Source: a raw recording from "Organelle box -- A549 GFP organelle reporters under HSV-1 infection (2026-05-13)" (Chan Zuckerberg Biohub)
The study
Live A549 human lung adenocarcinoma cells, each well carrying one of eight GFP-tagged organelle markers, were left uninfected or given mCherry-tagged herpes simplex virus 1 (HSV-1) at MOI 3, and imaged by spinning-disk confocal every 3 h.

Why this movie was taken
It is one of 15 infected fields (well B4) with the VPS35 marker; 9 uninfected fields (well A4) serve as control. Fields of one well may overlap and are not independent replicates. It was not chosen for what it shows. Four panels show one field: top left, GFP-VPS35 (retromer / endosomes), maximum projection that may miss part of the cell depth; top right, label-free phase, one plane; bottom left, viral mCherry, which fills infected cells, one plane; bottom right, Hoechst (DNA), one plane. Scale 0.352 µm per pixel. Eight frames, at 0, 3, 6, 9, 12, 15, 18 and 21 h after virus was added. Cells can move, divide or detach unseen between frames. Fluorescence is shown at gamma 0.7 with fixed contrast; the brightest parts can saturate. Bleaching, drift and focus are not corrected.

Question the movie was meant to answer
Do the VPS35 signal, cell shape, viral mCherry and nuclear DNA stain change over 21 h after virus is added, and if so when and in which cells?

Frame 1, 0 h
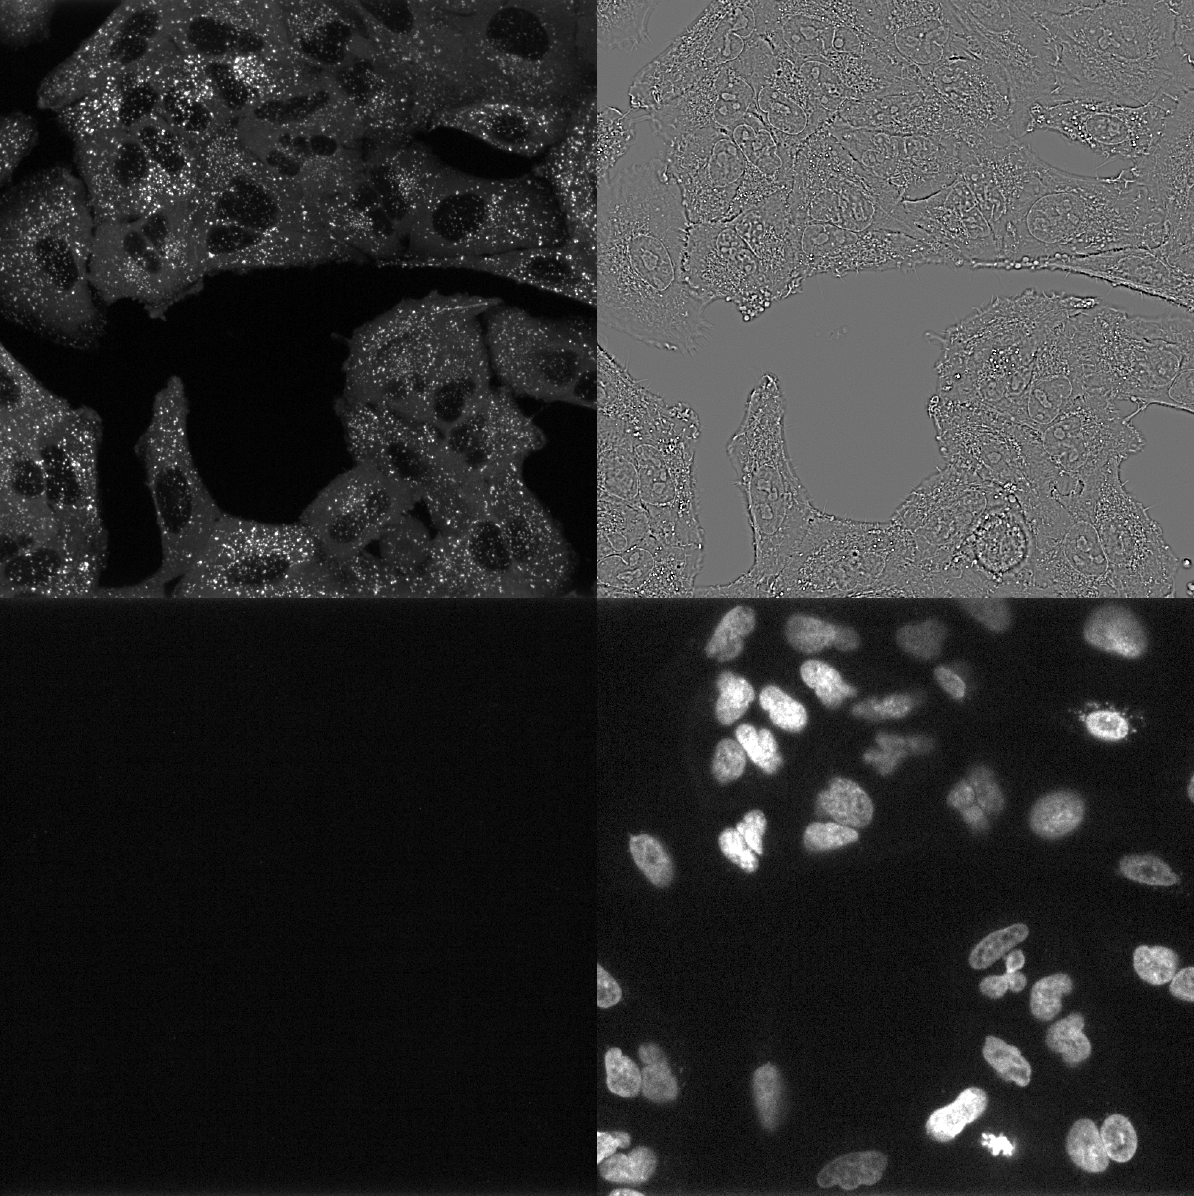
These are A549 lung carcinoma cells, epithelial in origin, spread flat in islands with bare gaps between them. VPS35 is the core subunit of retromer, which cycles between the cytosol and endosomes and, as known from other work, returns cargo receptors to the Golgi or plasma membrane instead of letting lysosomes degrade them. HSV-1 delivers its genome to the nucleus, replicates there and later wraps new capsids in Golgi- and endosome-derived membranes. The experiment therefore asks whether retromer endosomes, cell shape and chromatin change as infection proceeds.

At 0 h, the cells look as they would before any viral gene expression. No cell shows viral mCherry above background, which fits virus only just added but cannot show whether particles have bound or entered. GFP-VPS35 sits on many discrete puncta over a faint cytosolic pool, excluded from nuclei; some cells concentrate puncta beside the nucleus, others scatter them, and expression varies between cells. Phase shows adherent cells with clear nuclear outlines. One cell near the lower island's edge is rounded with compact, bright chromosomes, so it is in mitosis. Many nuclei are lobed, and one narrow cell has Hoechst-positive specks around its nucleus, possibly dye in lysosomes or early stress. These irregularities predate any viral effect and form the baseline.

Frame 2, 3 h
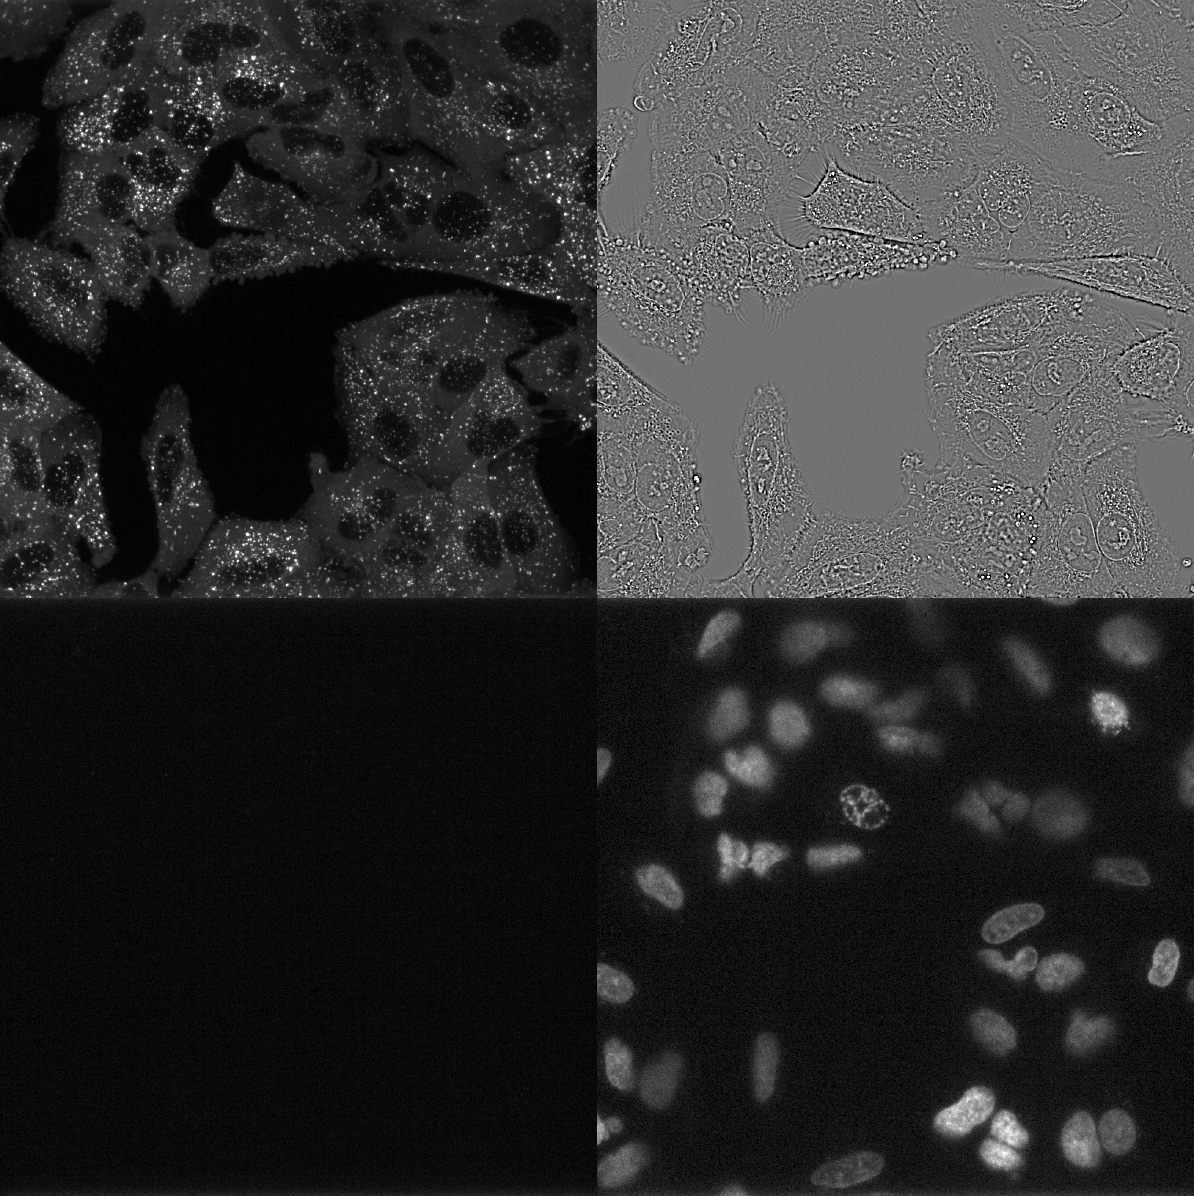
At 3 h no cell shows viral mCherry above background, so any infection is still before detectable reporter expression. GFP-VPS35 remains punctate over a faint cytosolic pool, giving no sign that retromer endosomes have reorganised.

Some cells are changing shape. In the upper island, one cell has pulled in, leaving retraction fibres and a new gap beside it. Its chromatin, evenly textured at 0 h, is now a coarse, bright-edged network in a somewhat smaller nucleus. This could be prophase condensation, early virus-induced chromatin displacement or early death; without mCherry these cannot be separated. A neighbour along the free edge has narrowed and is lined with blebs, and a cell beside the lower island has also contracted. Ordinary motility or early infection could explain these.

The mitotic cell has probably divided, as two compact nuclei now lie side by side there. The Hoechst-speckled cell persists. Hoechst is dimmer and softer in many nuclei, so bleaching or focus may explain that.

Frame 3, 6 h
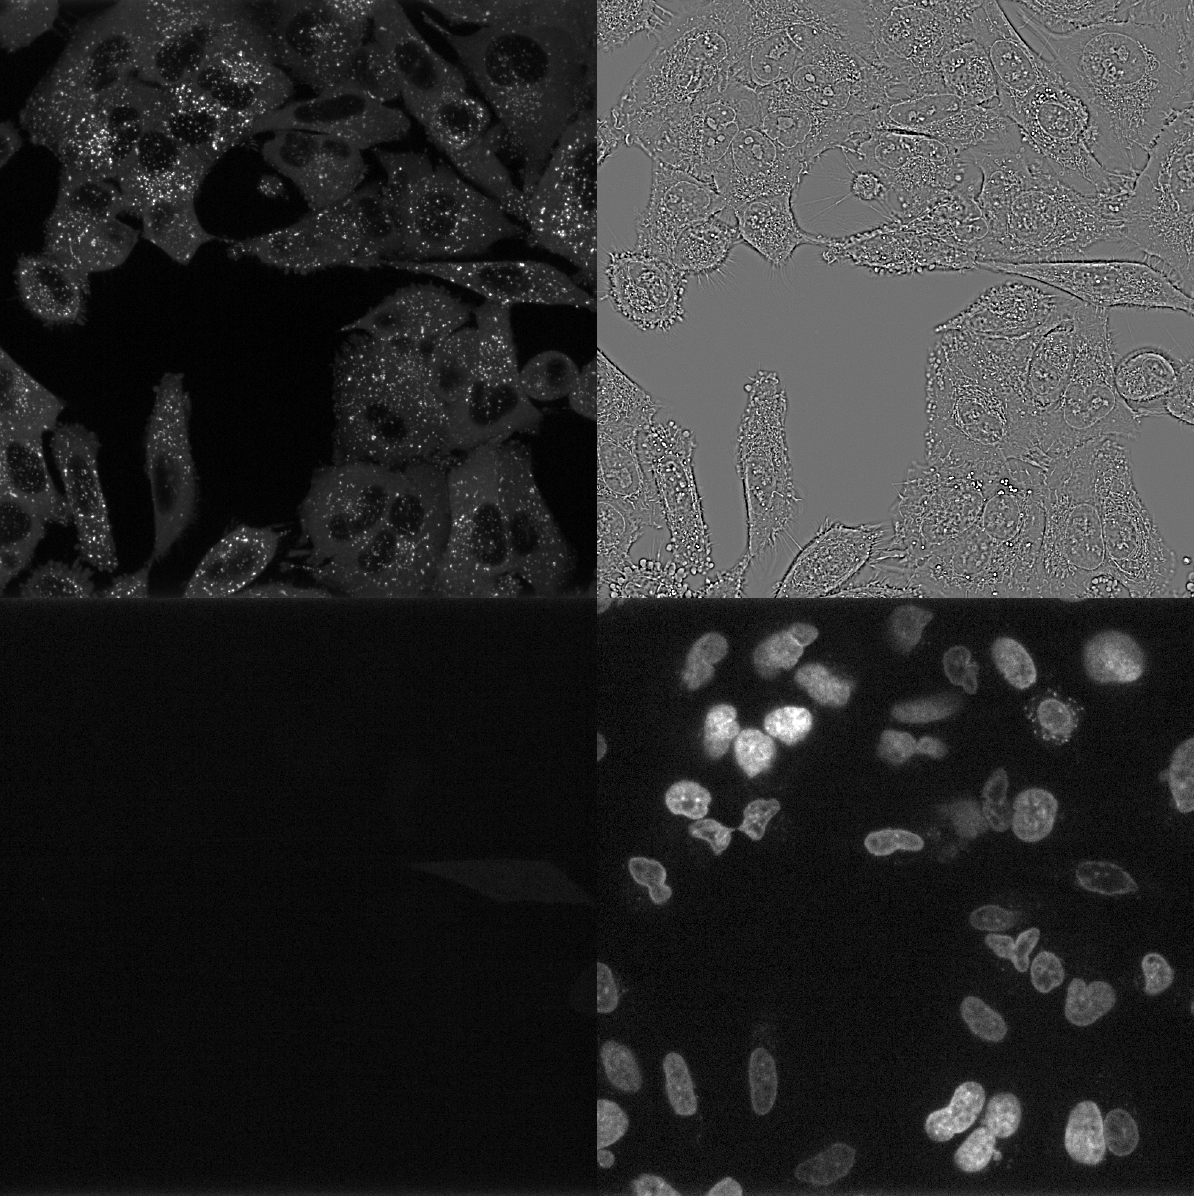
Viral gene expression has now reached detection in two cells: the long, thin cell along the free edge of the upper island fills faintly with mCherry, and a cell cut by the field edge beside the lower island is fainter still. Two more upper-island cells show only a trace. In the long cell, chromatin lies in a rim with a few specks around a dim interior. In HSV-1 infection generally, growing replication compartments push chromatin outward (PMC6832731), so this is probably an early form of that, although several nuclei in mCherry-negative cells also have rims. Retromer remains punctate in this cell, so VPS35 has not visibly redistributed as the reporter appears.

Contraction has spread among cells without clear mCherry. Several have rounded or narrowed, with blebs and retraction fibres, so they may be infected below detection, stressed or simply motile. Where the cell with networked chromatin stood, only a small body on retraction fibres remains, without detectable Hoechst. Death with detachment now seems likelier than prophase, though its loss was not seen.

Many nuclei are sharper and somewhat brighter, so focus explains the 3 h softness. They remain about a quarter dimmer than at 0 h, as in uninfected fields, so that part of the dimming is not viral.

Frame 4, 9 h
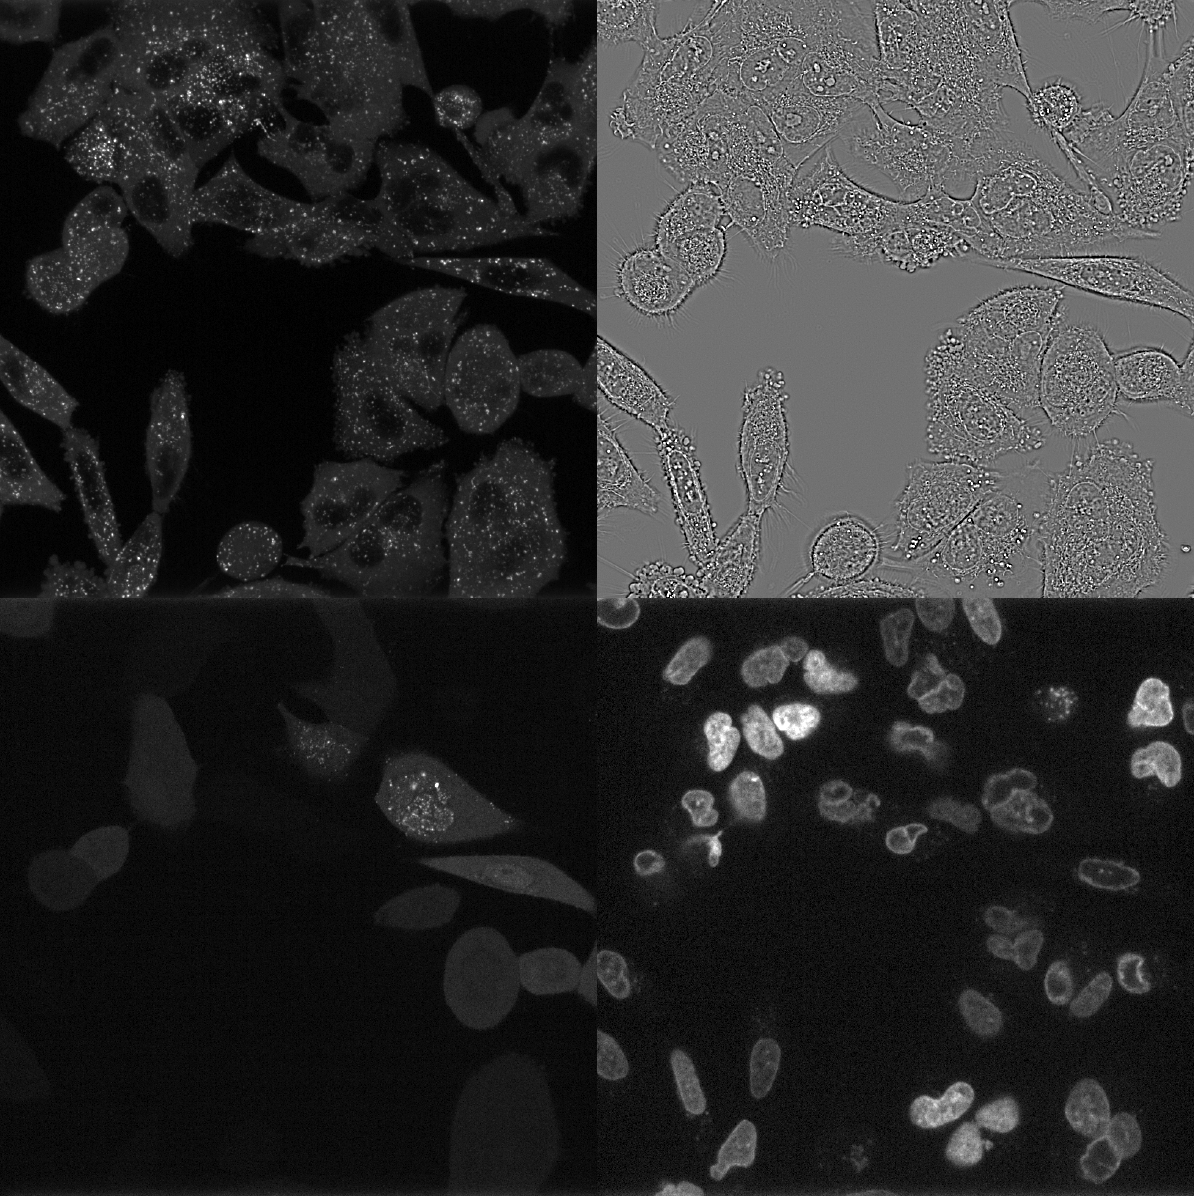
Viral gene expression has spread from two clearly positive cells to about fifteen, at very different levels. A neighbour of the first positive cell, with at most a trace at 6 h, is now the brightest. Its mCherry also forms puncta in or over the nuclei, as in one other cell; these could be viral protein assemblies, but the tag's identity is unknown. In the first positive cell, nuclear mCherry now exceeds the cytoplasm by about a fifth.

Some infected cells have probably fused. In the lower island, two cells separated by a clear border at 6 h now form one evenly filled territory with three nuclei, one hollowed and two still filled. Nuclei at different stages can thus share one reporter level. The brightest cell's two touching nuclei may have joined likewise.

Chromatin hollows in many positive cells, strengthening the replication-compartment reading, though one positive upper-island cell keeps fairly even chromatin.

Several positive cells are rounded, including a pair at the left free edge, and cells now cover about 60% of the field against nearly 70% at 6 h, while uninfected fields fill in. Infection therefore probably drives some of the contraction. The Hoechst-speckled cell has also rounded, with barely detectable mCherry. VPS35 stays punctate even in the brightest cell; puncta look finer in the rounded pair, which cell thickening could explain.

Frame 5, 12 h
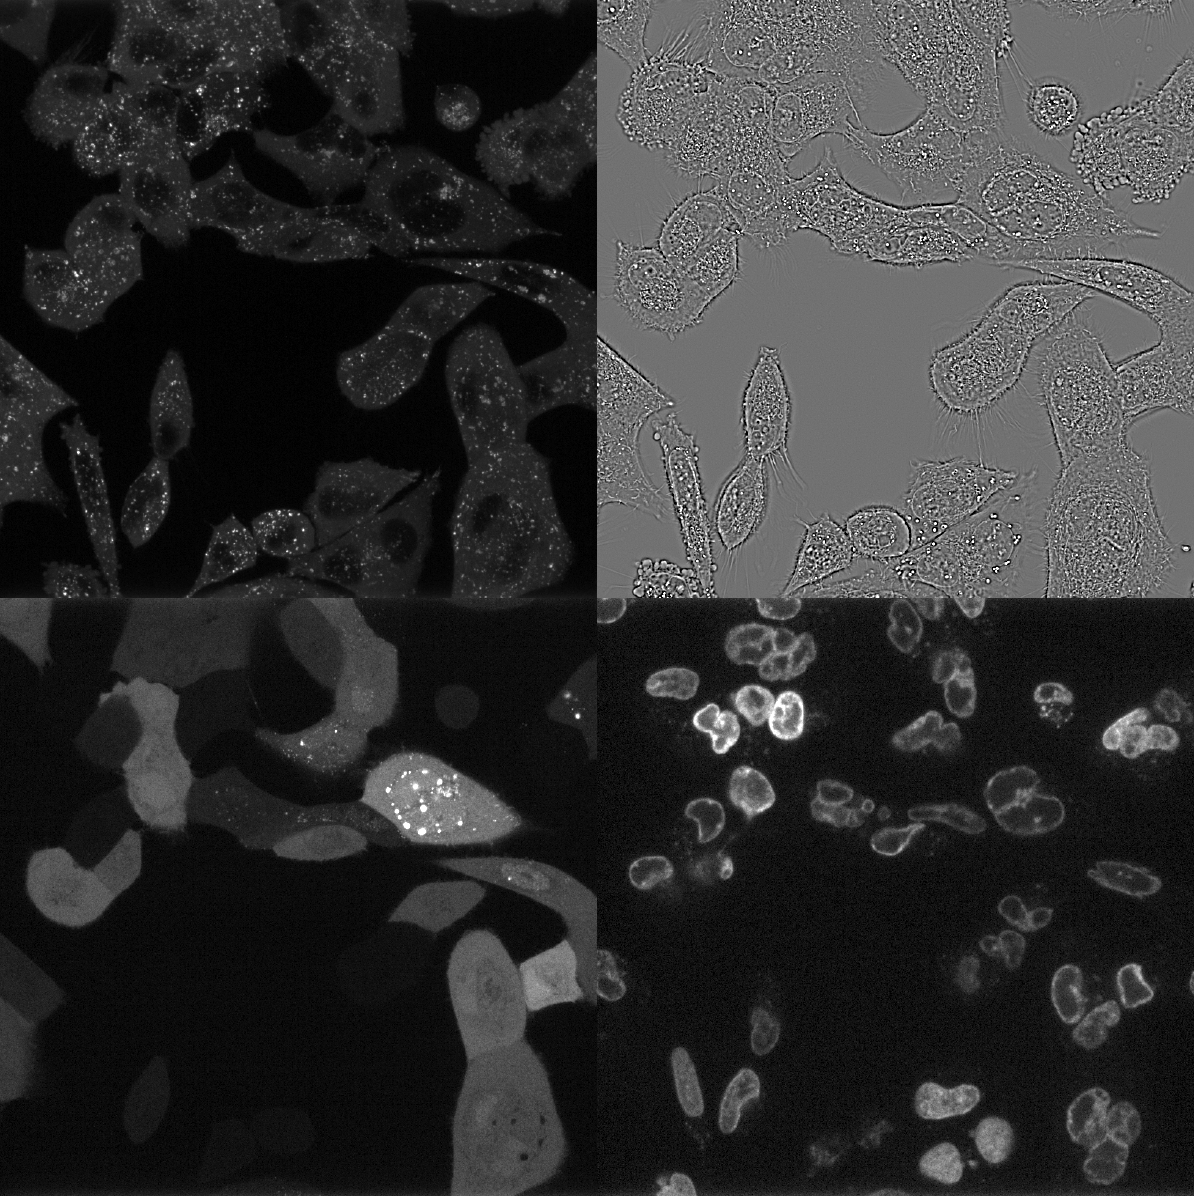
Viral gene expression has become widespread: mCherry now fills most cells, though unevenly, and several near the lower island have risen sharply since 9 h. The rounded Hoechst-speckled cell is now faintly but clearly positive, so infection has reached it too. In the brightest cell, the fine puncta have given way to fewer, larger globules, mostly over its two enlarged, touching nuclei. Viral protein may have accumulated and coalesced there, but one plane cannot separate nuclear from overlying assemblies.

Chromatin margination advances with the reporter. The bright, filled nuclei of the upper island now have sharp rims around dark interiors, consistent with expanding replication compartments. Some of their cells are only dimly positive, so the coupling is loose. Nuclei in near-negative cells at the bottom stay more evenly filled.

Shape follows infection less closely. The rounded pair at the left edge has partly respread while brightening, so contraction was not a one-way step towards death. Its VPS35 puncta look distinct again, supporting cell thickening.

Retromer endosomes are beginning to regroup. In the brightest cell, VPS35 puncta gather in a loose cluster in the notch between the two nuclei, and larger VPS35 patches appear in other infected cells. Uninfected fields show no such coarsening, so bleaching alone does not explain it.

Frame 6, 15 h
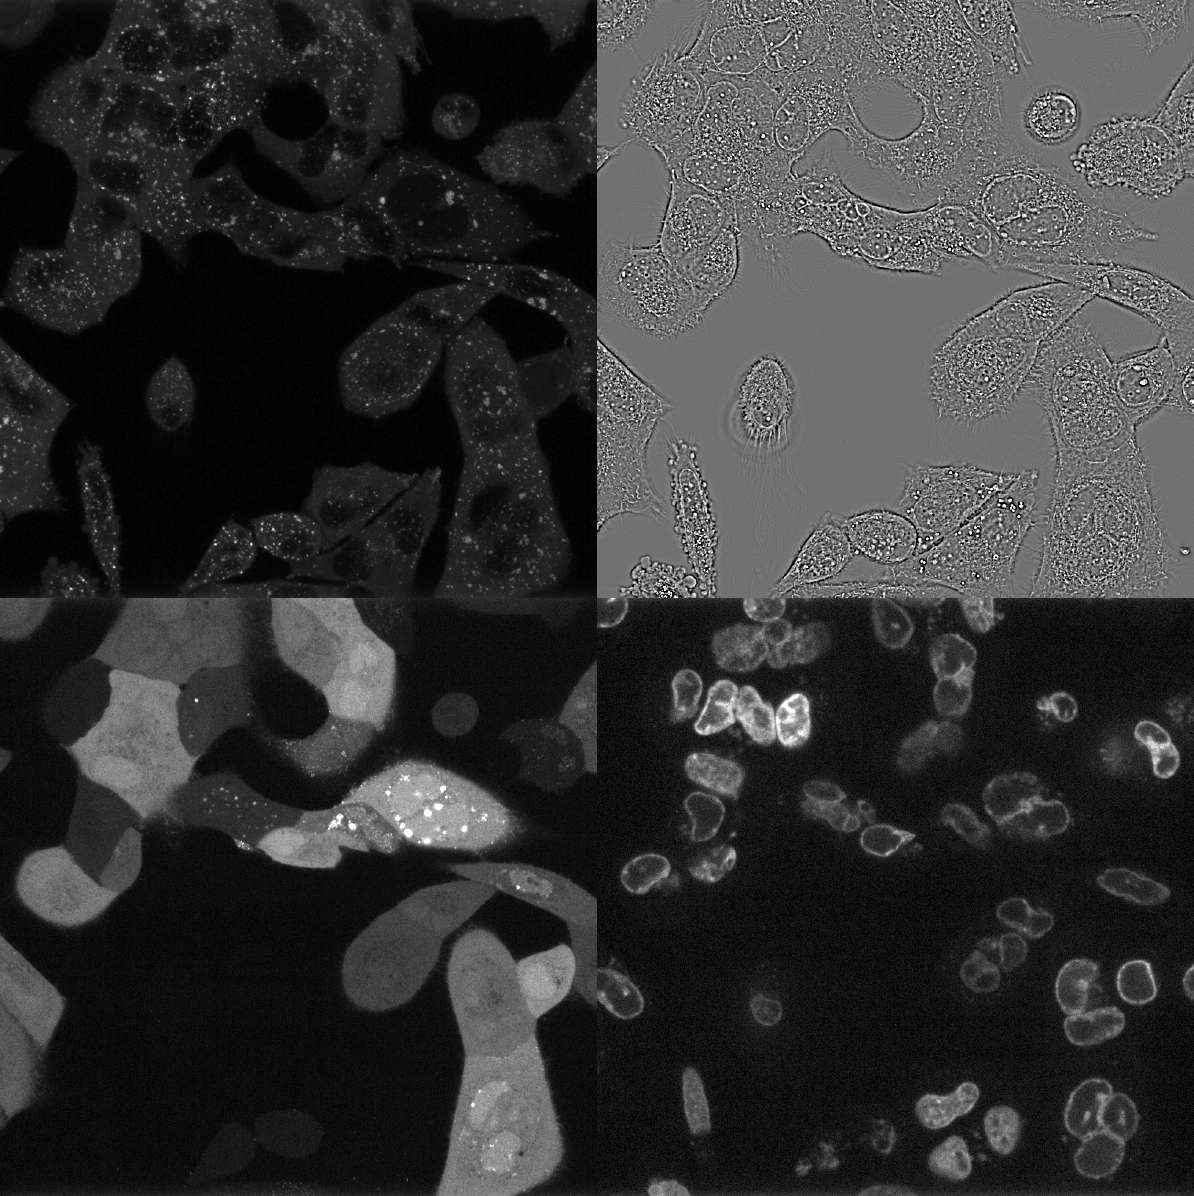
Infected cells are moving deeper into viral expression, and mCherry is visibly concentrated in several nuclei. In the large cell of the lower island, nuclear regions that barely stood out at 12 h are now brighter than the cytoplasm and contain puncta; they match nuclei with marginated chromatin. Some upper-island nuclei do the same. Viral protein is probably accumulating in replication compartments, although the tag's identity is unknown. In the brightest cell, some globules now lie at or beyond the Hoechst rim, so the 12 h nuclear reading cannot hold for all of them.

Cell fusion is probable in the upper island: a dim cell that had about a quarter of its bright neighbour's mCherry now matches it, the border between them has vanished, and three nuclei share the territory. A dim cell can therefore gain reporter by merging as well as by its own expression.

Infection also reaches laggards: the near-negative partner in the paired cells beside the lower island now fills with mCherry. Bottom cells still without clear mCherry keep more evenly filled nuclei.

Of two spindle cells in the gap, the faintly mCherry-positive one has disappeared, leaving retraction fibres. The other, never clearly positive, has contracted, with an out-of-focus rim beneath or above it that may be the detached neighbour.

VPS35 stays punctate without wholesale dispersal, but the brightest cell's loose cluster has compacted into large bodies.

